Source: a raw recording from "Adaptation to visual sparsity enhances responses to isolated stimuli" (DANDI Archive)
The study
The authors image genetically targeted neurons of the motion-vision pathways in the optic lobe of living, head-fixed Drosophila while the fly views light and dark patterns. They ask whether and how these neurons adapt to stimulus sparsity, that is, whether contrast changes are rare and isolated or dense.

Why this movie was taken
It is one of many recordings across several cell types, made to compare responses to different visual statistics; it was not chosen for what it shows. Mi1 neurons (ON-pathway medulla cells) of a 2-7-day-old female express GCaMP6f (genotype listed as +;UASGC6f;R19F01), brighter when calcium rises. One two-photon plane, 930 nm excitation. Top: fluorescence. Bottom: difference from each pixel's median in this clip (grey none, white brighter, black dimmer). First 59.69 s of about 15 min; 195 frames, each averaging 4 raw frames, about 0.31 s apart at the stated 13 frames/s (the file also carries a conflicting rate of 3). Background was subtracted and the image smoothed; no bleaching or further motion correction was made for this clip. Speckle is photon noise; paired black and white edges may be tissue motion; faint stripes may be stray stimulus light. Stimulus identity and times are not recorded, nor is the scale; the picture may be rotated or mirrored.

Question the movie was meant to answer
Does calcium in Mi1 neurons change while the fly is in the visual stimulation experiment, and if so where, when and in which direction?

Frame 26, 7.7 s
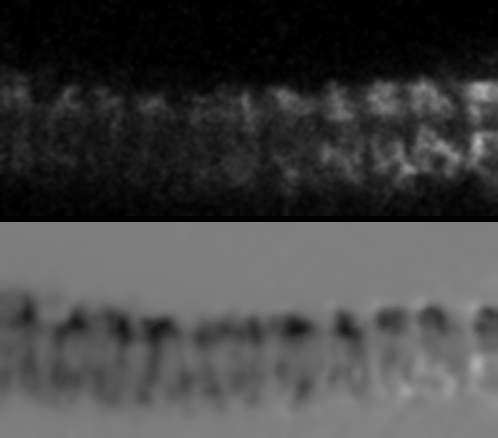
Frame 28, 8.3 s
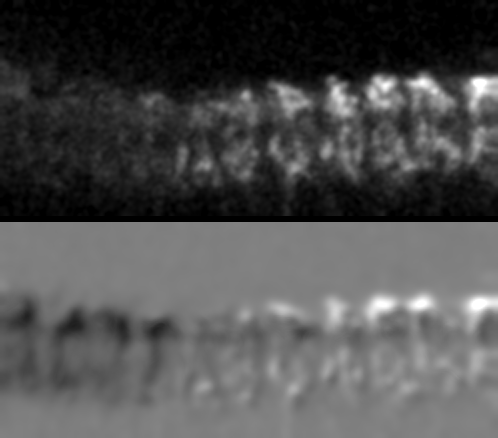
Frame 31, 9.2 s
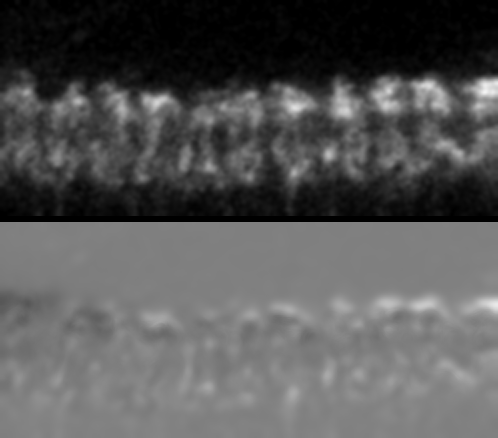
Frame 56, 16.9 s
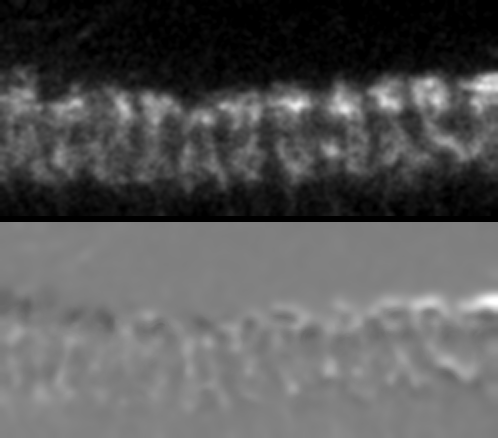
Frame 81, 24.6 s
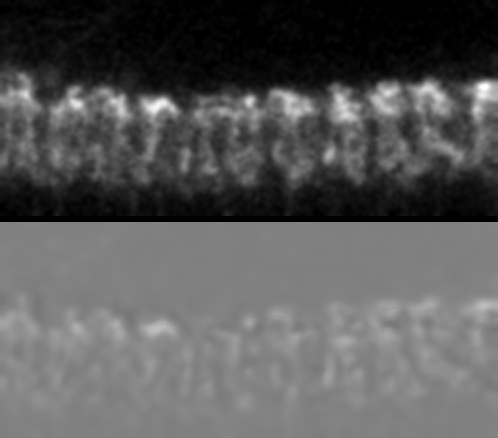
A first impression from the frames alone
The high plateau coincides with a reversible change in the optical section. Seen: a bright curved process and a bright spot in the other band are distinct from about 9 to 34 s, absent in the lit frames at 4.3-6.8 s, and blurred or gone by 37-40 s. Tuft shapes at 40-47 s resemble those at 4.3-6.5 s more than those on the plateau. The notes treat the change after 37.5 s as a new tilt; near this end it looks more like a return to the earlier section. Inference: calcium state and tissue position entered a joint episode together. Local changes are first clear at 38.5 s, soon after the geometry returns. Swelling or a sustained fly movement could cause both. A focal change could also have hidden part of the light response, though loss of the cells from view is unlikely.

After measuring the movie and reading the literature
Fly brain tissue shifts as calcium plateau begins
In one fly, a row of visual neurons turned bright for about 40 seconds just as the tissue jerked into a different optical slice; the slice came back after about 28 seconds while the cells stayed bright and weakly responsive for roughly 10 seconds more, so a focus change alone does not explain the bright state, but its cause is untested.

What cannot be tested comes first. There is no voltage, potassium, behaviour, depth or stimulus record, so the cause of this episode is open. It is 1 event in 1 of 6 movies.

The first reader noticed that the long bright period in these Mi1 neurons is seen through a different slice of tissue. That is correct. Frames at 4-7 s resemble those at 40-48 s (0.86-0.91) far more than the plateau (0.71-0.76), in 3 of 3 windows, and a bright spot rises in contrast from 0.19 to 0.75 and falls to 0.22. Calcium level does not explain it: 39-44 s is as bright as the plateau, in the earlier slice.

'Coincides' needs narrowing. The tissue jerks at 7.4-8.3 s, as the plateau begins. It relaxes about halfway near 27 s, moves out again near 31 s, and is back by 36-38 s. The cells stay bright until about 48 s. They share a beginning, not an end.

The plateau rises from right to left over 1.0-1.2 s, whereas two earlier flashes lit all columns within about 0.1 s. I first read this as an abnormal wave. A later test weakens that: in another Mi1 fly the response at the same moment is also ordered, over 0.7 s (r = -0.95), as are its other early responses. The onset may therefore include an ordinary response to a third flash.

What the other fly lacks is the plateau. It and an L3 fly follow a flicker of about 2 s until about 17 s. Here the modulation is 0.005-0.019 across 8 bins, against 0.117-0.443 in the other Mi1. It is reduced, not abolished. A flash near 39.7 s raises the other Mi1 by 145% and this one by 8%, though the slice has already returned. A focus change alone therefore does not account for the weak responses. This comparison assumes a shared stimulus: supported over the whole clip (p = 0.011) and at 0-7.3 s (p = 0.006), not at 49-59.7 s (p = 0.50).

The likeliest reading, by inference, is an internal or fly-state episode. Two versions are about equally likely: sustained movement or arousal, and a brief event like spreading depolarisation, known in fly brain after pump block or anoxia (PMC3236231). A stimulus account remains at about 0.2.

The abstract does not mention this, and the full paper was not available. The slice change is an ordinary imaging hazard; the plateau that begins with it should be checked before such minutes enter visual averages. A behaviour camera, red structural marker and volumetric imaging would decide.

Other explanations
1. Focal change makes the plateau or hides the responses (about 0.07). For: section and brightness change within the same frames at 7.4-9 s. Against: equal brightness in two sections; weak response at 39.7 s although the section has returned.
2. Sustained movement or arousal displaced the brain and excited Mi1 (about 0.3; inside the internal-event total). For: fast jerk, wobble, reversible; movement shifts the focal plane in mice (PMC7318612). Against: plateau outlasts displacement by about 10 s. No behaviour record.
3. Stimulus-driven onset, then steady light or an altered stimulus (about 0.2, raised after). For: third flash at the same time, ordered onset in the other Mi1. Against: that fly and the L3 fly keep flickering to about 17 s and have no plateau. The shared protocol is inferred: derivative correlation of this movie with the other Mi1 is 0.29 over the whole clip (shift-null p = 0.011) and 0.79 at 0-7.3 s (p = 0.006), but -0.03 at 49-59.7 s (p = 0.50), which counts against it late in the clip.
4. Retinal movement (about 0.03): would shift receptive fields, not give a uniform plateau.
5. Indicator ceiling hiding intact responses: possible contributor; left columns exceed the plateau at 46.8 s (0.278 against 0.243), so there the ceiling was not reached. It still needs a sustained rise.
6. Features depend on calcium alone in a fixed plane: rejected.

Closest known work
Nearest opened: PMC3236231 (passages): Drosophila brain K+ surges and comas after ouabain or anoxia, with DC shifts. Same: transient reversible loss of function in the fly brain. Different: provoked, single-electrode, no calcium imaging in visual columns. What is left as new: an apparently unprovoked optical episode in 1 fly with a reversible change of section; its identity as SD is untested.
PMC5579280 (passages): chill-induced SD in locust ganglion, 1.8 mm/min (IQR 1.7-4).
PMC10683553 (passages): anoxic SD in locusts; describes calcium entry, swelling and propagation.
PMC8044138 (passages): SD occurs from insect to man; mouse seizure work.
PMC7318612 (passages): axial motion during locomotion distorts two-photon signals in mice; nearest to the ordinary reading.
PMC10103069 (passages): retinal muscles shift receptive fields.
PMC5398573 (fly SD commentary): not available. Spong et al. 2016, SD in the Drosophila brain, cited in checks, not opened.

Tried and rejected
Went against my reading: (a) ordered onsets in the other Mi1 fly: 7 of 7 responses between 3.4 and 17.4 s have r of -0.74 to -0.98 along the row, spans 0.15-0.71 s, so order alone does not mark an abnormal wave; (b) residual flicker in this fly exceeds off-frequency amplitude in 8 of 8 bins (0.005-0.019 against 0.003-0.007); (c) protocol match fails at 49-59.7 s (p = 0.50); the earlier p = 0.02 used windows chosen after seeing traces; detrended cross-correlations were ambiguous; (d) 14.5 s and 39.7 s bumps (0.018-0.019) sit at the 95th percentile of plateau noise (0.019); (e) a displacement wave following calcium was not resolved.
Rejected: calcium-only appearance; gradual drift unrelated to the onset; low-light noise; display saturation, 0.013% of plateau band pixels.
Processing: 4-frame averaging (0.31 s) and smoothing cannot make a 1.0-1.2 s order or different shapes at equal brightness. The authors' motion correction could hide or alter the in-plane jerk, so its size and exact timing are uncertain, but in-plane alignment does not explain new structure. The median panel was not used. Excerpting the first minute hides recurrence, and settling at the start of recording is possible.
Failed scripts: checks (upper-left fibre not measured).

